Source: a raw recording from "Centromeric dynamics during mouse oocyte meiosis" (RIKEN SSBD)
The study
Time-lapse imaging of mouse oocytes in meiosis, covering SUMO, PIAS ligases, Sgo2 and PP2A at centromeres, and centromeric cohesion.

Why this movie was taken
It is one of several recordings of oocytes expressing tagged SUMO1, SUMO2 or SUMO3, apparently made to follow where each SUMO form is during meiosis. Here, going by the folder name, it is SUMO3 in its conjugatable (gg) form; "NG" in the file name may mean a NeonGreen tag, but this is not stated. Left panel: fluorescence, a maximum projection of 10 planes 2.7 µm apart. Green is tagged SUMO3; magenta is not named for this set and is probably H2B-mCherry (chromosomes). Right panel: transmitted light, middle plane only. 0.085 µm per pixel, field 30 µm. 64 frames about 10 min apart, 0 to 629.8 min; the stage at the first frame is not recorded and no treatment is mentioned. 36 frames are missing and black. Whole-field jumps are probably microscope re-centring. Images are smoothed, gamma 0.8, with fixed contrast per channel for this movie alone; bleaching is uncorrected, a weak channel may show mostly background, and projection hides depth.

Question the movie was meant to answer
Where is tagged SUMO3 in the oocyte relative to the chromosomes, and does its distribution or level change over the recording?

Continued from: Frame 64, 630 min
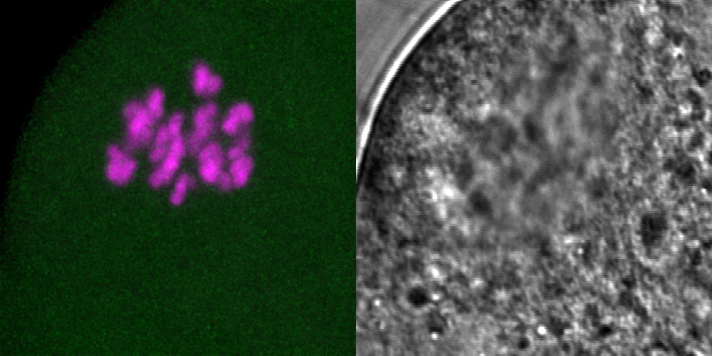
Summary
This oocyte passes from prophase I into meiosis II, with most tagged SUMO3 confined to the nucleus beforehand. At 0 min SUMO3 fills the germinal vesicle, with brighter foci over chromatin. Breakdown occurs by 20 min; the soluble pool probably disperses into the much larger cytoplasm, while a weak coat stays on chromatin. By 110 min separate bivalents are visible and that coat has faded to at most a trace. Their tapering and alignment between 180 and 280 min suggest opposing kinetochore pull resisted by chiasmata and arm cohesion, although outliers continue to shift. A loose plate forms by 340 min. Between 430 and 460 min homologues segregate and the first polar body largely forms; anaphase itself is missed. Separase presumably removed arm cohesin while Sgo2-PP2A protected centromeric cohesin. Chromosomes cluster at 490 min without forming an oocyte nucleus, and carry SUMO3 again until about 540 min. They loosen by 550 min and regroup by 610 min, remaining condensed and probably in prometaphase II at 630 min, with no sign of sister separation.

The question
The movie answers this partly. Tagged SUMO3 is nuclear at 0 min, concentrated in foci beside the nucleolus and over chromatin patches. At 20 min it weakly coats most chromatin, with one focus. Through meiosis I (110-460 min) there is at most a trace on chromosomes. It returns weakly but clearly to the oocyte's chromosomes at 490-540 min and is back near the cytoplasmic level from 550 min. Meanwhile faint midzone foci (460 min) are followed by a bright, chromatin-free body between oocyte and polar body (490-550 min), probably midbody material. Cytoplasmic SUMO3 rises from about 340 min to the end. Without a centromere marker, or a way to distinguish conjugated from free SUMO3, a small centromeric pool cannot be excluded. Three other oocytes with this construct show the variability: two form the same body, one of these also has the chromosome coat between divisions, and the third, still undivided at 630 min, shows SUMO3 on its bivalents in meiosis I.

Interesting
1. SUMO3 coats the oocyte's chromosomes only between the divisions (490-540 min) and is lost as they separate into prometaphase II. The signal is clear, and bright meiosis I bivalents lack it, so spill-over from the chromatin marker is unlikely; the cause is a guess. A dip in Cdk1 activity could allow conjugation. A conjugation-deficient SUMO3, a centromere marker and a Cdk1 reporter would test this.

2. SUMO3 collects in a chromatin-free body near the polar body boundary, brightening from 490 to 550 min. Its position between the sets, and a similar origin from a midzone band in two other oocytes, favour the midbody, which in mouse oocytes is a large, translationally active structure [PMC10654508]. It is not visible at 610 min, probably because the polar body shifted. Testing needs a midbody marker such as MKLP1, plus a conjugation-deficient SUMO3.

3. Cytoplasmic SUMO3 rises steadily from about 340 to 630 min, against bleaching and without brighter chromosomal H2B, so depth is an unlikely cause. A late rise also occurs in three other SUMO3 oocytes and one SUMO1 oocyte. Diffuse chromatin-marker signal rises slightly too, which fits continued synthesis of both tagged proteins; release from conjugates could add to it. Whole-oocyte intensity with translation blocked, alongside immunoblots, would help.

